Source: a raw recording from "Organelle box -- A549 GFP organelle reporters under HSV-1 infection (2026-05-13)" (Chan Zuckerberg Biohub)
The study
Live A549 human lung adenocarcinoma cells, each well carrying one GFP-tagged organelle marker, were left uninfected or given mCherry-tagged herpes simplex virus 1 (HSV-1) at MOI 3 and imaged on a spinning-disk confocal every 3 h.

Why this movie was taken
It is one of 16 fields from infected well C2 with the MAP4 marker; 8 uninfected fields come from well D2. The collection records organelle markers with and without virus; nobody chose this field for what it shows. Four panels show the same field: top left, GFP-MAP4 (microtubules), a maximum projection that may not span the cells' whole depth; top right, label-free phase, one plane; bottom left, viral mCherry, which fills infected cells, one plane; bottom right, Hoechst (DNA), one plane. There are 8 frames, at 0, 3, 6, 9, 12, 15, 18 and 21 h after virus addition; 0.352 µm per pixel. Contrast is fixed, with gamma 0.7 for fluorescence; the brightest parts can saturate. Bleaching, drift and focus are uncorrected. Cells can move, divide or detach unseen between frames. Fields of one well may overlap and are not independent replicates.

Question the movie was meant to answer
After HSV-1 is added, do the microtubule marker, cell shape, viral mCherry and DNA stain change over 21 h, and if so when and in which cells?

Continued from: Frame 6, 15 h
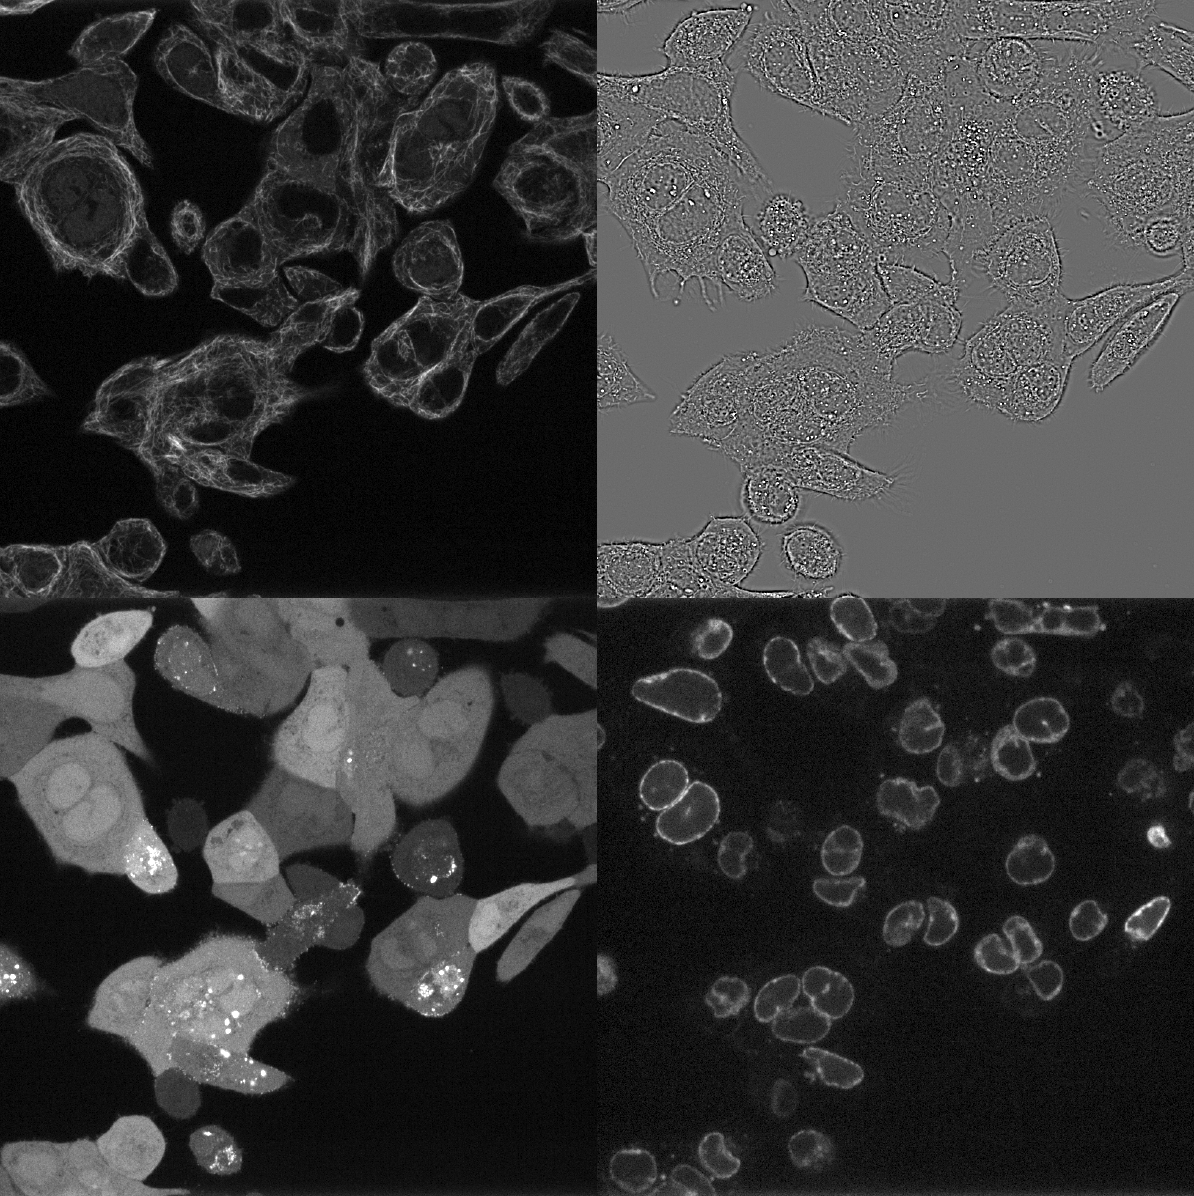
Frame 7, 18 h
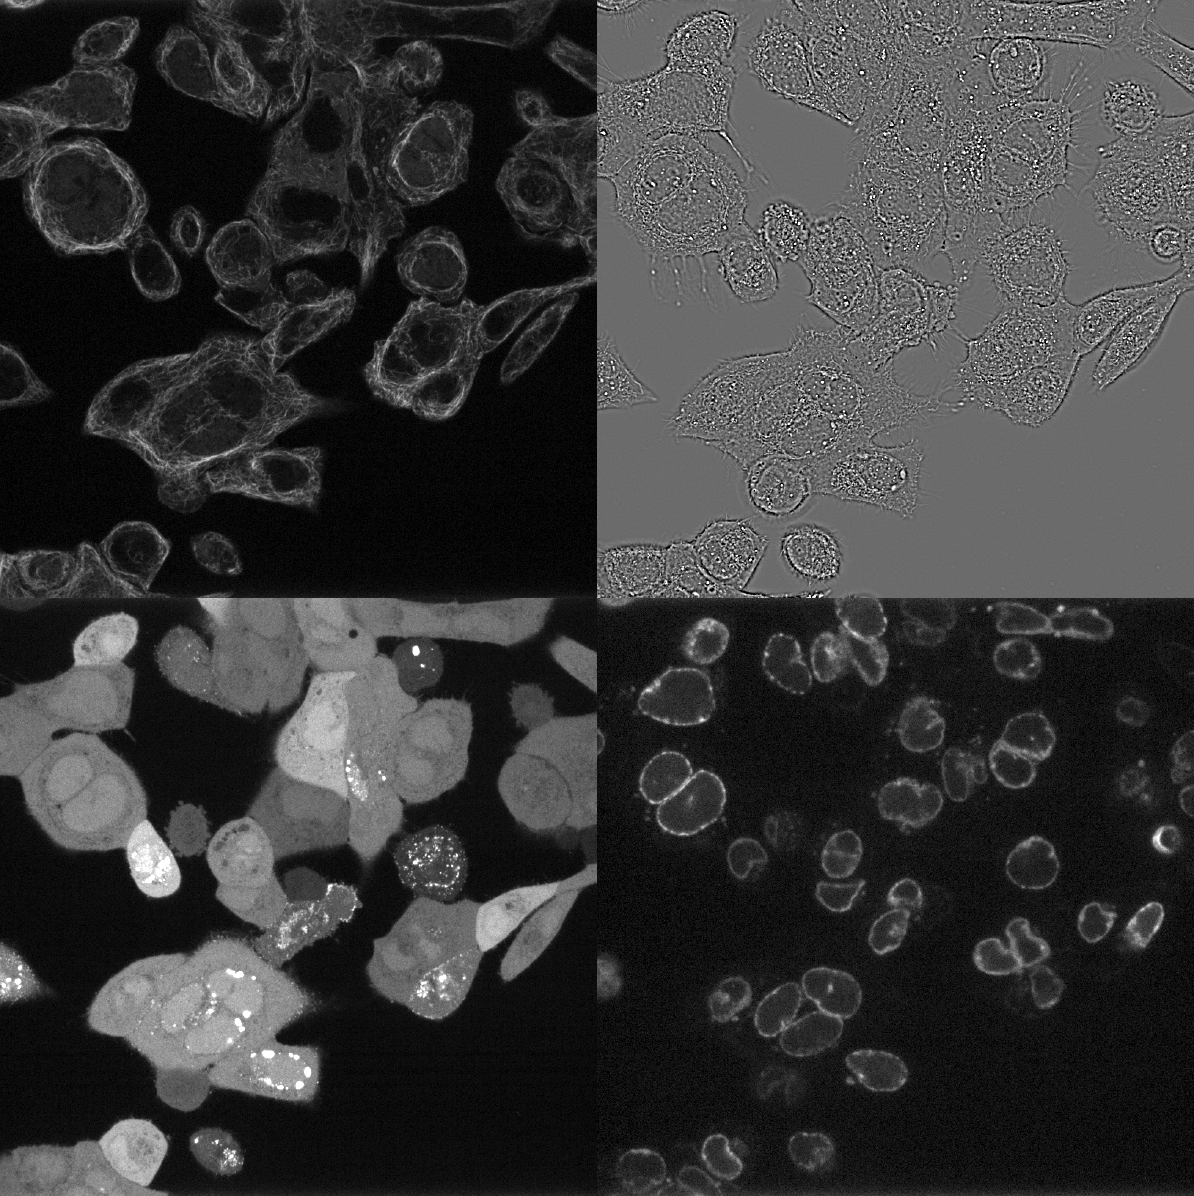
Infected cells are now retracting as their microtubules gather around the nuclei, while viral mCherry collects into larger bodies. The large binucleate cell and the paired-nucleus cell at the upper right have drawn in, leaving thin processes in phase, probably retraction fibres. MAP4 bundles encircle their nuclei, and the multinucleate cell has also lost much of the mesh over its nuclei, so this is probably real remodelling, though depth may contribute. In infected fibroblasts, microtubules likewise clear from the juxtanuclear region and form thick bundles around it (PMC7948757).

In the small neighbour of the multinucleate cell, large mCherry bodies now line the nuclear edge, consistent with accumulating viral product. The rounded cell at the middle right instead has many fine puncta spread through it.

The multinucleate cell still holds its three nuclei within one outline, supporting the fusion seen at 9 h, while that small neighbour has spread as a distinct cell. The central strip's neighbour has a clear outline, weakening that fusion case. The vacuolated central cell and the cell below it have lost their mCherry step: the lower cell rose by nearly half while the upper one barely changed. Mixing could do this, but so could independent catch-up.

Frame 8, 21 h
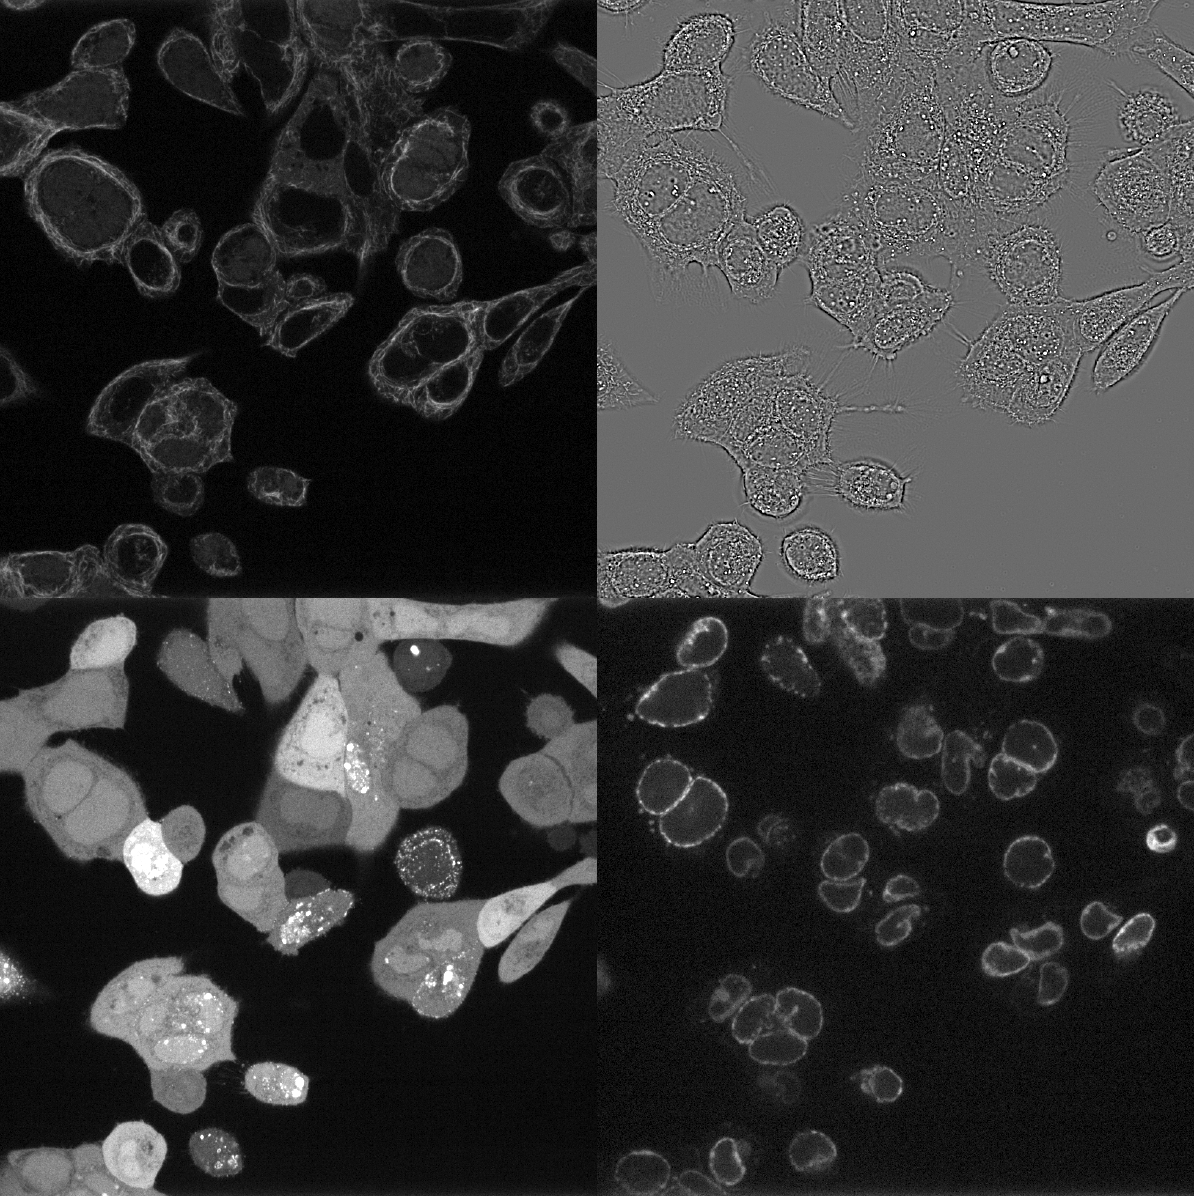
Infected cells are now pulling in their edges and losing contacts, most clearly in the lower island. The multinucleate cell has withdrawn its spread margin, leaving thin retraction fibres in phase, and its MAP4 filaments have closed into bundles around three nuclei. Its small neighbour has rounded up, joined only by fibres, and its nucleus is smaller in Hoechst. Weakening adhesion with continued contraction probably drives this. The cells still hold diffuse mCherry, so they have not obviously lysed.

Viral product keeps collecting: bodies at the central strip's nucleus have grown, while the rounded middle-right cell's puncta now trace its nuclear and outer edges, consistent with particles at membranes if the tag is on a virion protein.

The vacuolated cell and the one below remain matched in mCherry, but MAP4 still outlines them separately, so fusion is unproven. The lower island's left lobe also has its own MAP4 outline, further weakening its fusion case. Sharp steps beside the bright central cell show that infected neighbours can stay unfused.

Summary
HSV-1 turns the A549 nucleus into a site for viral replication while the cell keeps making viral protein, fuses with some neighbours and reorganises its microtubules. At 0 h, mCherry was at background, MAP4 marked fine spread meshes and most nuclei had textured DNA. Two cells already carried faint mCherry at 3 h, and about half a dozen were clearly positive by 6 h. Hoechst-poor hollows, probably viral replication compartments pushing host chromatin aside, appeared at 6 h and marked about two-thirds of measurable nuclei by 12 h. By 15 h nearly all cells carried mCherry, and many held puncta. Some neighbours probably fused early: a pair at the left by 6 h, then the three-nucleus cell and the upper-right pair by 9 h, all still undivided at 21 h. Later matches in mCherry did not prove mixing. Microtubules shifted from meshes to bundles and rings around nuclei, first at 12 h and strongly from 15 h, when some cells also gained diffuse MAP4. Cells drew in their edges at 18–21 h, leaving retraction fibres, without obvious widespread lysis. Expression stayed asynchronous, probably reflecting different viral doses, entry times or cell states.

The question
This movie answers largely yes: all four readouts change, and two uninfected fields help assign the changes to infection. Viral mCherry is clearest: two cells at 3 h, more at 6 h, most by 9 h, nearly all by 15 h; the uninfected fields stay dark. Hollow nuclei begin by 6 h, in eight of ten measurable mCherry-positive nuclei but one of 27 negative ones, and none were scored in the uninfected fields. Microtubules become clearly ringed at 15–21 h, most visibly in the binucleate, multinucleate and upper-right paired-nucleus cells, whereas uninfected cells keep spread meshes. MAP4 brightness within cells falls about 44% over 21 h, against 5% and 19% in the uninfected fields, so bleaching alone is unlikely; lower expression or focus could contribute. Cell cover shrinks from about 53% to 39% of the field while it grows in both uninfected fields. Late retraction is clear at 18–21 h, but rounding alone is nonspecific because compact cells exist at 0 h. Wells may differ, cell merging was not scored in the controls, and 3 h gaps limit cell tracking.

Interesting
1. Viral mCherry takes different forms: the large binucleate cell stays mostly diffuse, while the rounded middle-right cell gathers puncta at its margins by 21 h. This could reflect infection stage or blocked assembly or egress. The difference is clear, its cause unknown. Identify the tagged protein, then image it with capsid and glycoprotein stains, with electron microscopy of matched cells.

2. The binucleate cell's nuclei enlarge by about 70% in combined section area between 6 and 21 h, and their Hoechst rims become more beaded by 21 h. Other nuclei show similar beading. Gaps in marginalised chromatin are known late in HSV-1 infection and may serve capsid exit (PMC5378911). Enlargement is fairly secure, beading less so in one plane. Test with z-stacks, lamin and ICP8 labelling, and a viral polymerase inhibitor.

3. Diffuse MAP4 appears within nuclear outlines in some ringed cells from 15 h, whereas the brightest central cell gains haze in its cytoplasm and keeps a dark nucleus. MAP4 may detach from microtubules and enter only some nuclei, perhaps where the nuclear envelope is altered; projection could mimic part of this. The contrast between cells is fairly secure, its cause unknown. Test with confocal stacks, tubulin co-staining and FRAP.

